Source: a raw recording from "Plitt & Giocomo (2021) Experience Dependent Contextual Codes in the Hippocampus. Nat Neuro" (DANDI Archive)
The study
Head-fixed mice run along virtual-reality linear tracks whose appearance can be blended between two extremes (morph 0 and morph 1) while hippocampal CA1 is imaged. Groups differ in which morphs they saw in training; the study asks how prior experience shapes CA1 representation of position and context.

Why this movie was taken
It is one recording of many, not chosen for its content. Awake male mouse R2 (CaMKII-cre) is in the rare morph group, trained largely on the extremes. Excitatory neurons express GCaMP6f (brighter as calcium rises with firing), imaged by two-photon in the CA1 pyramidal layer. Left: fluorescence. Right: same field, rise above each pixel's clip median divided by local noise; active cells are bright spots, fine speckle is noise. The clip lasts 44.95 s (140 frames, about 0.32 s apart, each averaging 5 raw frames, then smoothed over neighbours), so fast timing is blurred and activity present most of the time is hidden on the right. Frames are rigidly aligned; scale unknown. Laps: 29 (morph 0) to 1.2 s; 30, 31 and 32 (all morph 1) at 2.8-20.1, 22.4-37.4 and 39.2 s onward. Rewards: 9.4, 31.4, 42.8 s. The mouse is nearly still about 14-18 s; licking mainly 5.2-11.0, 14.2-15.8, 24.5-32.9 and 42.0-44.4 s.

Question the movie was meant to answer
Which CA1 cells change fluorescence, when and where in the field, and does this relate to track position, lap, running or reward?

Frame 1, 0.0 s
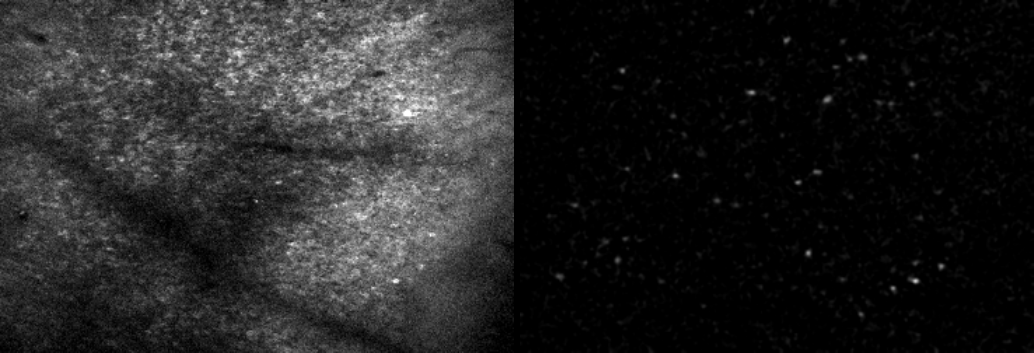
The pyramidal cells of CA1 are packed here into a dense sheet, seen as a grainy carpet of GCaMP6f fluorescence crossed by dark bands that are probably shadows of overlying blood vessels. Each cell receives input from CA3 and entorhinal cortex, while local inhibition keeps most cells quiet. In other work, many of these neurons act as place cells, firing in a restricted part of a track, and some change their firing, or "remap", when the surroundings change. A burst of spikes lets calcium in and GCaMP6f brightens, then fades over hundreds of milliseconds, so the signal outlasts the firing. This mouse, trained largely on the two extreme morphs, is finishing a morph 0 lap before three laps in morph 1, so we can ask which cells follow position, context, running or reward.

Right now the population is sparsely active: perhaps a couple of dozen cell-sized spots rise above their own medians, scattered across the sheet with no obvious clustering of neighbours. One cell in the patch below the central vessel is bright in both views, so it is probably firing or has just fired. Another, in the bright upper patch, stands out only in raw fluorescence, which could mean high resting signal or sustained activity. One frame cannot identify any of them as place cells.

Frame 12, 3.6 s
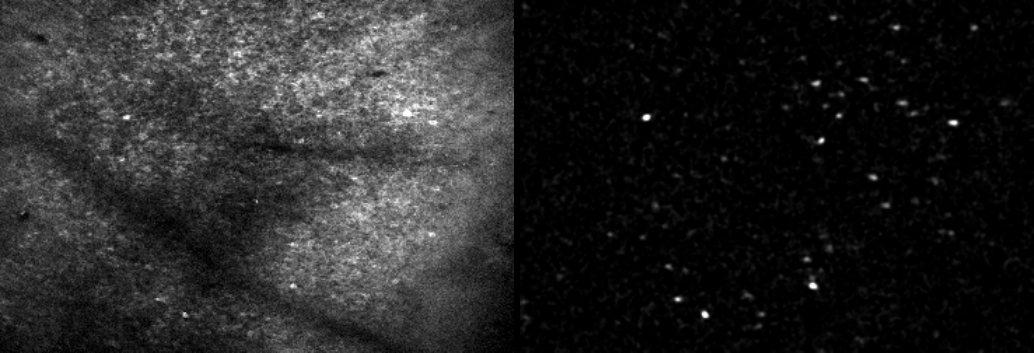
CA1 surges as the mouse runs through the end of the morph 0 lap, then hands over to new cells for lap 30 in morph 1. Clear transients rise from about ten at the start to roughly thirty by 1.3 s, just as the lap ends, and most are over within a second. The bright cell below the central vessel is already dark by 0.6 s, so it was at the end of a transient. A neighbour in the same patch rises from 0.6 s, peaks near 1.3 s and is gone by 2.9 s. Between laps, two upper-patch cells and one at the far edge light up. Around the new start, a cell at the outer edge of the upper patch brightens by 2.9 s and stays on at 3.6 s, joined by scattered cells near and on both sides of the diagonal vessel.

This relay fits cells tuned to successive positions, their firing probably shaped by CA3 and entorhinal drive under inhibition, but one pass cannot separate place from context, fast running or chance. If the late group marks the start of morph 1, it should return near 22.4 and 39.2 s.

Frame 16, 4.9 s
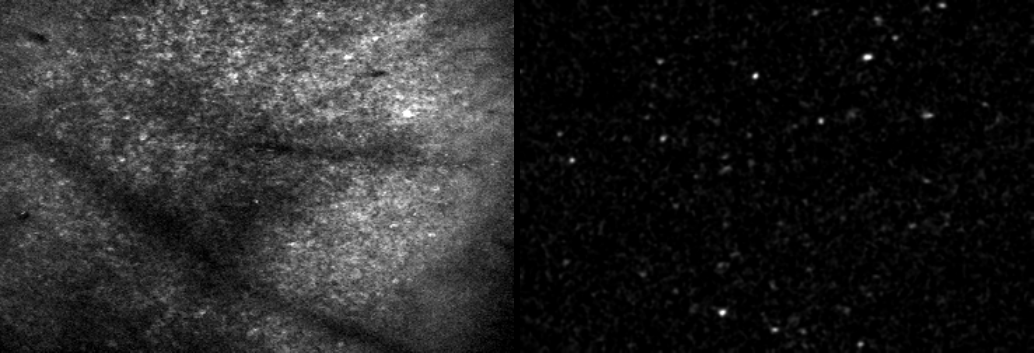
The lap-start group switches off within about a second and different cells take over, so early morph 1 is carried by a relay rather than a fixed ensemble. The cell at the outer edge of the upper patch has fallen by more than half at 3.9 s and is gone by 4.2 s. Two cells flanking the diagonal vessel stay bright at 3.9 s, weaken at 4.2 s and are nearly lost by 4.5 s, probably as spiking stops and calcium is cleared. The cell at the far side of the upper region, bright in both views, is still strong at 4.5 s and faint only by 4.9 s. By then, two other upper-patch cells and one beyond the diagonal vessel are active.

Cells near one another take turns: below and inward of the far-side cell, another rises at 3.9 s and peaks at 4.2 s. In other work, CA1 place cells show no anatomical ordering by firing position, even among nearest neighbours [PMC12933062], which this fits. Neither reward nor the main licking has begun, so neither readily explains this turnover; position remains plausible, but running, elapsed time or chance do too.

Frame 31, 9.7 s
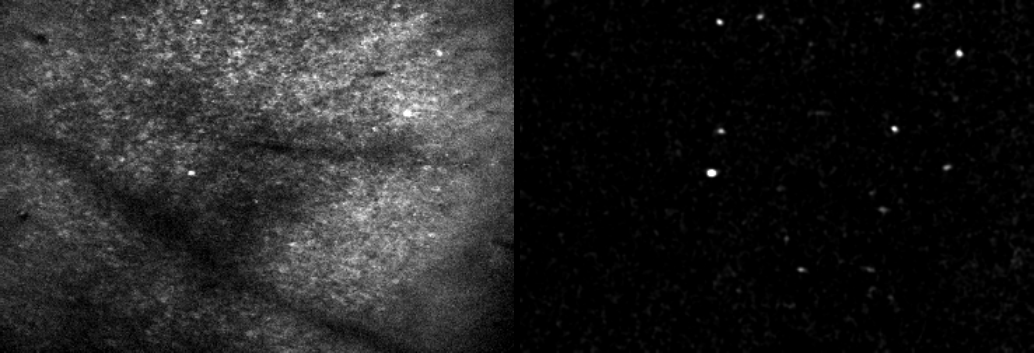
The relay continues through the approach to reward but thins as the mouse slows, with visible transients falling to about half between 5 and 9 s. The cells bright at 4.9 s are silent by 5.8 s. A pair in the shaded zone below the central vessel, a cell just above that vessel and one at the far edge of the upper region are then active, mostly persisting to 6.5 s. By 7.1 s most have faded and an upper-patch cell shines strongly; it is gone by 8.1 s, when only a few lower-patch cells stand out. This turnover during nearly continuous licking argues against licking alone driving these transients, and fits successive place fields.

The strongest cell, between the diagonal and central vessels, is already bright at 9.1 s and stays on through reward at 9.4 s, when the mouse is near 326 cm. Several upper-region cells are half-way up at 9.1 s and full by 9.4 s, so they too begin before delivery or at it, and smoothing blurs the order. Position, braking or anticipation fits both better than delivery. A cell just above the outer central vessel is the clearest late riser, at 9.4-9.7 s, so reward could contribute there. Return near 31.4 and 42.8 s would link either group to reward.

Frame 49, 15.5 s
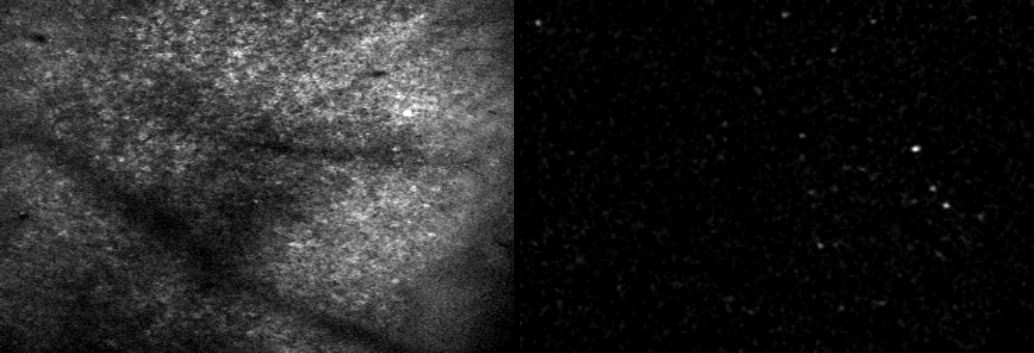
The population sinks to one of its sparsest states while the mouse stands nearly still after reward, then recovers when it runs on and makes a second stop. The strong cell between the vessels weakens from 11.0 s and is dark by 11.6 s, and the upper cells seen at 9.7 s are mostly gone within a second, so neither group shows a lasting reward response. A lower-patch cell, modest since 10.0 s, is strongest at 11.3-12.0 s and faded by 12.6 s. The mouse advances only a few centimetres in this time, so this is not an ordinary field crossing; firing tied to this resting place, or a delayed reward signal, is likelier, and it ends as running resumes.

New cells follow during the run from about 333 to 410 cm. A cell at the central vessel and one on the outer side of the lower patch come on by 13.3-13.9 s, as the mouse nears its next stop, and remain on at 15.5 s. Around ten scattered cells are bright together at 14.2-14.9 s, just as it halts, and most fade by 15.5 s. Resumed licking, arousal or a sharp-wave ripple, when CA1 cells fire together at rest, could drive this brief group, but ripples are far too fast to resolve here.

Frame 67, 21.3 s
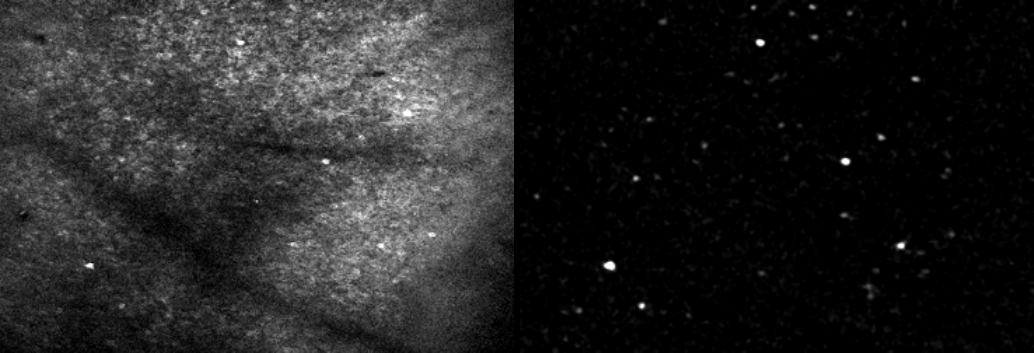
CA1 goes quiet while the mouse stands nearly still at about 410 cm, then the relay restarts once it moves. From 15.5 to 17.5 s only a few cells rise above their medians, so the ten-cell burst was a brief event rather than a lasting resting state. The persistent cell at the central vessel stays on, with a dip around 17.1 s, until 18.8 s, well past the end of licking, then is faint at 19.4 s and gone by 20.0 s. The lower-patch cell that came on with it lasts to about 17 s. Since both began while the mouse was still approaching, they fit the stopping place or braking better than immobility itself, and not licking. In other work, CA1 place cells keep signalling location during immobility [PMC13400744]. A cell just above the first switches on at 16.5 s and stays bright until 18.4 s; the mouse has not moved, so location alone does not set this firing.

After movement resumes, strong transients spread across the sheet, with largely different cells at 19.4, 20.4 and 21.3 s. Running probably restores theta-paced input that drives successive place cells. The 21.3 s group, including strong cells beyond the diagonal vessel and just below the central one, switches on at 20.7 s, after the lap has ended, so it has no clear track position and may reflect the transition or running.

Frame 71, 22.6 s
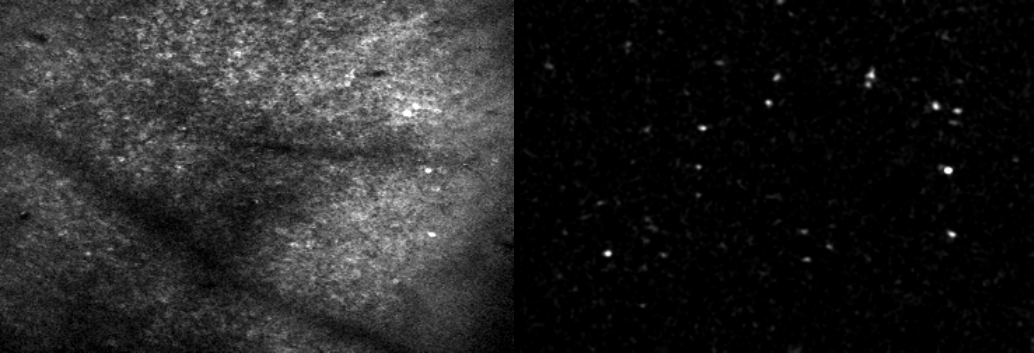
CA1 crosses from the inter-lap period into lap 31 by staggered handover, not a single switch at the start. The strong cell just below the central vessel is lost by 22.0 s. Beyond the diagonal vessel, one cell fades as its close neighbour takes over, again showing that adjacent cells fire at different moments.

A second set, including two cells along the outer side of the lower patch and one in the upper patch, rises around 21.7-22.0 s and remains active at 22.6 s, though some are weakening. These cells lead the 22.4 s lap start by more than smoothing readily explains, so the start cannot be their trigger; running or the transition between laps may drive them. At 22.6 s, a few further upper-region cells appear, and these are better candidates for early-track firing.

A pair at the outer edge of the upper patch is active near the lap 30 starter, but each cell lies more than one cell width from it, so they are neighbours rather than a repeat. One of the two lower-patch cells does sit where a fainter transient occurred around the lap 30 start. The earlier group as a whole has not returned, so the two starts share few cells.

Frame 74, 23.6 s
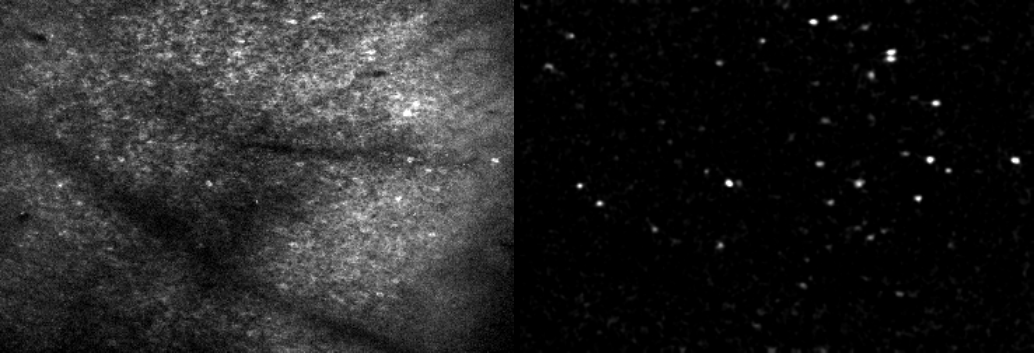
Early lap 31 recruits a second wave of CA1 cells as the cells active around the start drop out, so the relay continues onto the track. The cell on the outer side of the lower patch near the central vessel stays bright through 23.3 s and is weaker by 23.6 s, while its close neighbour rises. An upper-patch cell peaks around 23.0-23.3 s and then fades. Two adjacent cells beside it come on nearly together, one slightly ahead, so neighbours can share timing as well as alternate, as expected if tuning is largely unrelated to anatomy.

Two cells at the far edge of the upper patch and two just beyond the diagonal vessel rise by 23.0 s, after the start, and persist. These fit early-track place firing better than the cells that led the start. The pair by the diagonal vessel are not the lap 30 starters, which lay far along that vessel. Two other cells do repeat: one of the far-edge pair and one in the lower patch occupy exactly the spots that lit about half a second into lap 30, at nearly the same track position, roughly 30 cm. Main licking and reward are still ahead, so neither readily explains this wave; elapsed time remains an alternative.

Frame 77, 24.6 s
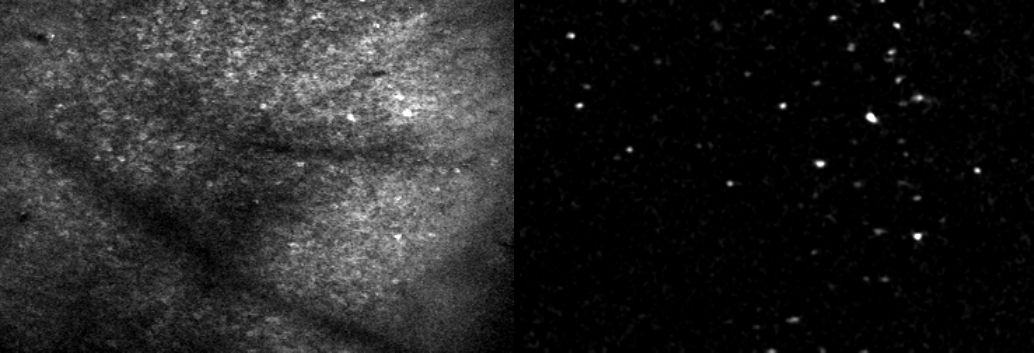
CA1 turns over again as the mouse nears the main bout of licking: much of the early-track wave shuts off while a new set comes on. The pair beside the diagonal vessel is lost by 23.9 s, and two outer cells near the level of the central vessel stay bright until then and are gone by 24.6 s. The adjacent upper-patch pair fades together more gradually, so these neighbours share offset as well as onset, possibly through common input or chance overlap of their fields.

A cell just above the central vessel goes from barely detectable at 23.9 s to strong by 24.3 s and is still bright, probably from a spike burst. In the lower patch, one cell fades as another takes over. Several of these rises precede licking at about 24.5 s, so licking is an unlikely trigger, though smoothing and anticipation limit that argument. An upper-region cell seen only at 24.6 s could be lick-related. Position remains plausible.

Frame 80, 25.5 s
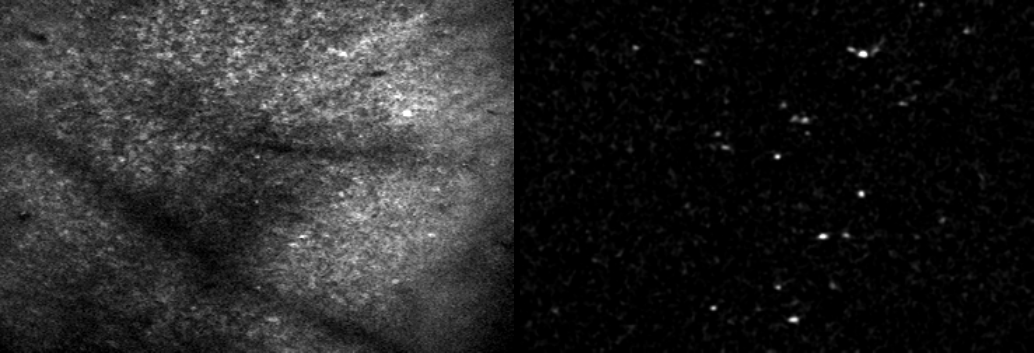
CA1 keeps turning over while the mouse licks, so licking by itself is unlikely to sustain most of these responses. The strong cell just above the central vessel is still bright at 24.9 s, drops sharply by 25.2 s and is lost by 25.5 s, as expected when a spike burst ends and calcium is cleared. A cell below that vessel and one in the lower patch also fade out, at different times.

Their replacements are staggered too. In the upper patch, one of two adjacent cells leads at 24.9 s and its neighbour dominates by 25.5 s. A cell beyond the diagonal vessel, faint at 24.6 s, stays bright from 24.9 s. Two cells below the central vessel and one in the lower patch become bright only at 25.5 s.

A cell beside the dominant upper-patch one was active at 4.9-5.2 s, when the mouse was at a similar position in lap 30. The two lie about one cell width apart, so they are more likely neighbours than one cell. The cells now active above the central vessel and beyond the diagonal vessel were not active then, so no positional repeat is secure here.

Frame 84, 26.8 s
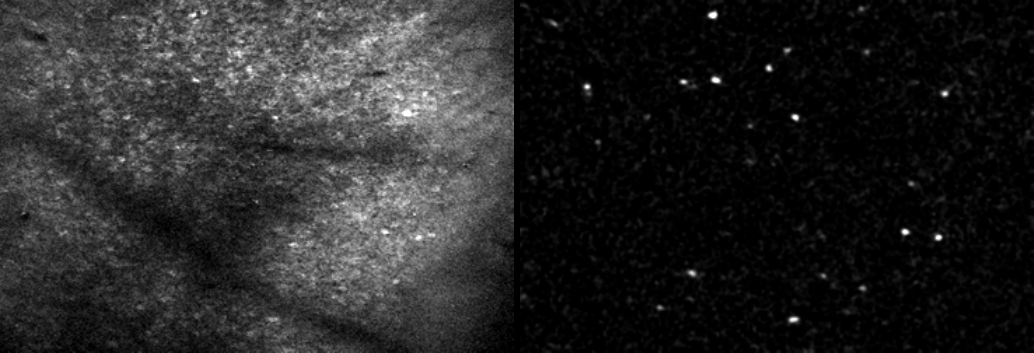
CA1 replaces most of its active set within about a second, although the mouse keeps licking and reward is still several seconds away, so neither readily explains the change. Two cells below the central vessel, which came on together at 25.5 s, stay bright through 26.2 s and are both nearly gone by 26.5 s, as if their drive ended together. A nearby lower-patch cell fades more gradually.

Two adjacent cells just above the central vessel rise together by 25.9 s but separate in offset: one weakens by 26.5 s and is gone by 26.8 s, while its neighbour stays bright. Shared onset therefore need not mean shared tuning.

The replacements begin at 26.5 s and strengthen by 26.8 s, in the upper region, the outer lower patch and beyond the diagonal vessel. Another cell beyond that vessel dims at 25.9-26.2 s and then recovers, probably through renewed spiking. Successive place fields fit this turnover, but a coordinated population shift is also possible.

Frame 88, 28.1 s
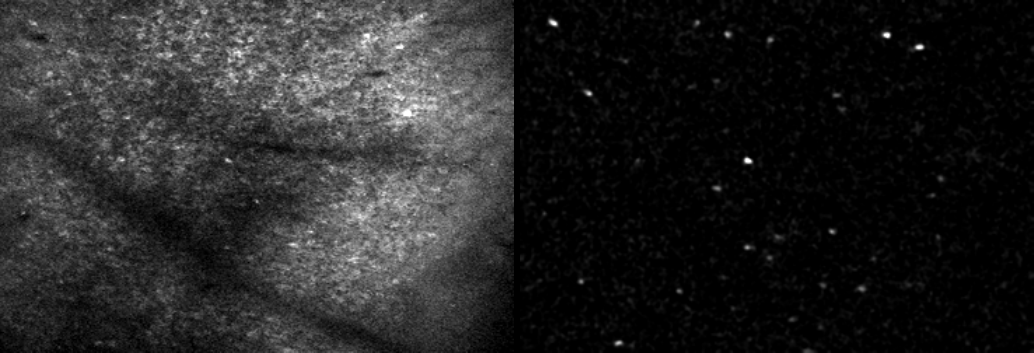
CA1's strongest cells thin out before the next handover: most of the 26.8 s set shuts down, leaving only two strongly active cells at 27.5 s among many weak transients, and the replacements build afterward. Cells just above the central vessel and beyond the diagonal vessel drop sharply by 27.2 s, and three in the upper region fade by 27.5 s, consistent with calcium clearance after spiking stops. Two outer lower-patch cells stay bright through 27.2 s, but one is faint by 27.5 s and the other only by 28.1 s, so they too have different offsets.

A cell at the far upper edge, faint at 26.8 s, peaks around 27.5 s and outlasts the lull. Another, between the diagonal and central vessels, climbs from faint at 27.5 s to strong at 28.1 s, when two upper-patch cells some cell widths apart also appear.

Licking continues throughout, so it explains neither lull nor recovery. Successive place fields with a gap between strong ones fit, as the mouse runs from roughly 190 to 250 cm. The cell between the vessels is not the one that was strong around the lap 30 reward: the two lie several cell widths apart. Its firing therefore says nothing about whether that earlier response followed place or reward.

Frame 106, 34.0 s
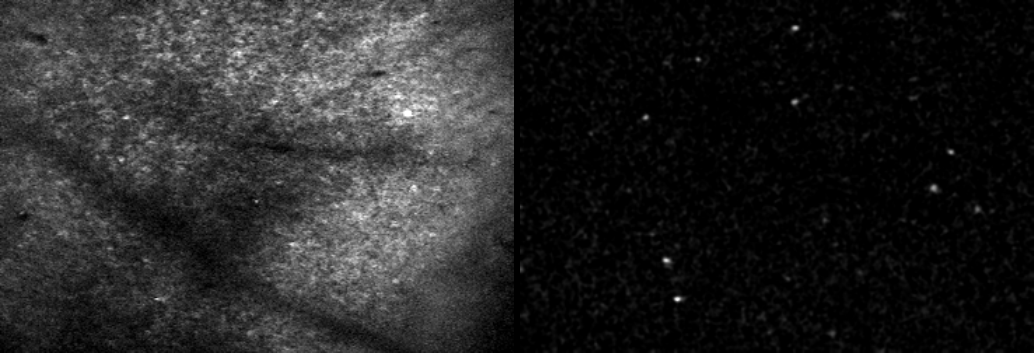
CA1 passes from a busy relay through a brief surge before reward to near silence while the mouse stands at the reward site, so delivery recruits no broad or lasting response. The cell between the vessels is dark by 29.1 s. A new strong set at 29.1 s, around and above the central vessel, is mostly lost by 30.1 s. Then about a dozen scattered cells switch on almost together at 30.4 s, a second before reward, as the mouse slows. Two in the upper patch are still bright at 31.0 s; one lingers weakly to 33.3 s. Position, braking or anticipation fits this group, since reward comes only at 31.4 s.

By 32.3-33.3 s only a handful of cells remain, much as in the unrewarded stop of lap 30, so stopping is a sufficient explanation for the thinning. A cell just beyond the diagonal vessel rises at 31.7 s and peaks at 32.0 s, and an upper-region cell switches on at 32.3 s and stays on past 33.5 s. Both follow delivery with the mouse hardly moving near 360 cm, so they are better candidates for a reward- or rest-related signal than for field crossing.

Another upper-region cell flickers on and off from 29.8 to 34.0 s, outlasting the main licking, so licking alone cannot explain it. By 34.0 s new cells appear near the outer lower patch and beyond the diagonal vessel, so the relay is resuming.

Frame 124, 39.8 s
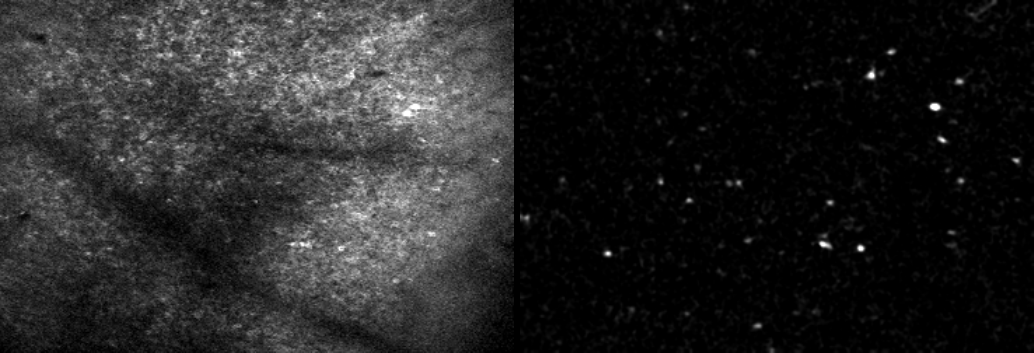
CA1 runs its relay through the end of lap 31 and the gap between laps, with no reward and only one very brief lick bout at 36.3-36.5 s, so neither is needed for most of these transients. A lower-patch cell, weak at 34.0 s, peaks at 34.9-35.6 s and fades by 36.9 s; the same cell fired at 13.3-13.9 s as the mouse ran through this part of the track in lap 30, a likely positional repeat. A cell beside the central vessel, which had also fired at 28.1 s, and another in the lower patch stand out at 35.9 s. In the upper patch, a cell strong at 36.9 s dims by 37.8 s as its close neighbour brightens.

The two cells that marked the long stop in lap 30 stay silent as the mouse passes the same place without stopping, so they needed the stop as well as the place. As the lap ends, several upper-region cells are active together at 37.8 s; two near the far edge persist to 38.8 s and are lost by 39.8 s. Most cells of this gap differ from those of the previous one, but a minority return, including a cell near the diagonal vessel and one above the central vessel.

By 39.8 s, 0.6 s into lap 32, the strongest cell is in the outer upper patch. It is too far from the lap 30 starter to be that cell, but several others now on, in the upper patch, at the outer edge and beyond the diagonal vessel, sit exactly where cells fired around the lap 31 start. That supports early-track firing.

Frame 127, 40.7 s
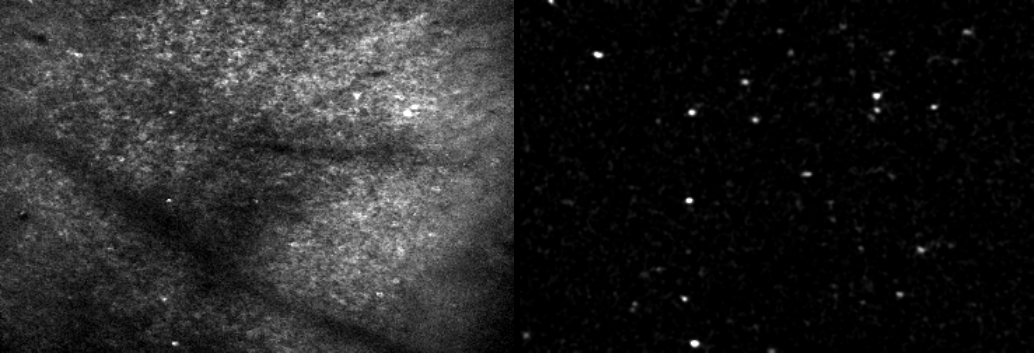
CA1 passes from the lap-start set to a new early-track set within about a second, each cell switching on its own schedule. The outer upper-patch cell stays strong through 40.4 s and is clearly weaker by 40.7 s. One lower-patch cell fades from 40.1 s, while its neighbour holds until 40.4 s and is then nearly lost. Deeper in the upper patch, a cell dims as the one just below it rises from 40.1 s and takes over by 40.4 s, another handover between close neighbours with different tuning or drive.

A cell at the diagonal vessel, modest at 39.8 s, is strong from 40.1 s, probably from a spike burst, and others beyond that vessel and in the upper region follow by 40.4-40.7 s. None of these is a cell of the lap 30 start, so they add no evidence for a repeat of that group. Other cells do repeat from lap 31: the dimming upper-patch cell and a lower-patch cell peaking at 40.1 s fired at the same early-track positions, and one of the neighbouring upper-patch pair probably did too. Licking and reward are still ahead, so position fits this match better than either, though time since the lap start runs almost in step with it.

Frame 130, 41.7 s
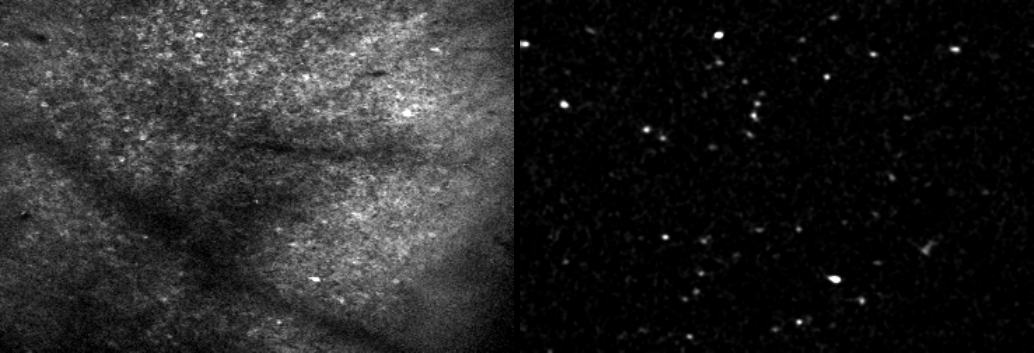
CA1 turns over again about 2.5 s into lap 32, as most early-track cells shut off by staggered steps while a new set builds. The upper-patch cell and the one at the diagonal vessel weaken sharply by 41.1 s and are gone by 41.4 s. A strong cell beyond that vessel holds through 41.1 s, then drops. Two upper-region cells above the central vessel instead peak around 41.1 s; as the one nearer the vessel fades, immediate neighbours come on by 41.7 s, so nearby cells here overlap rather than simply alternate.

The new set includes cells at both outer edges of the upper region from 41.4 s. A lower-patch cell climbs from weak at 41.4 s to very bright at 41.7 s, and another upper-region cell does much the same, probably through spike bursts. These rises precede the main licking at about 42.0 s and reward at 42.8 s, so delivery cannot be their trigger, though anticipation, and smoothing for licking, remain possible. Successive place fields still fit.

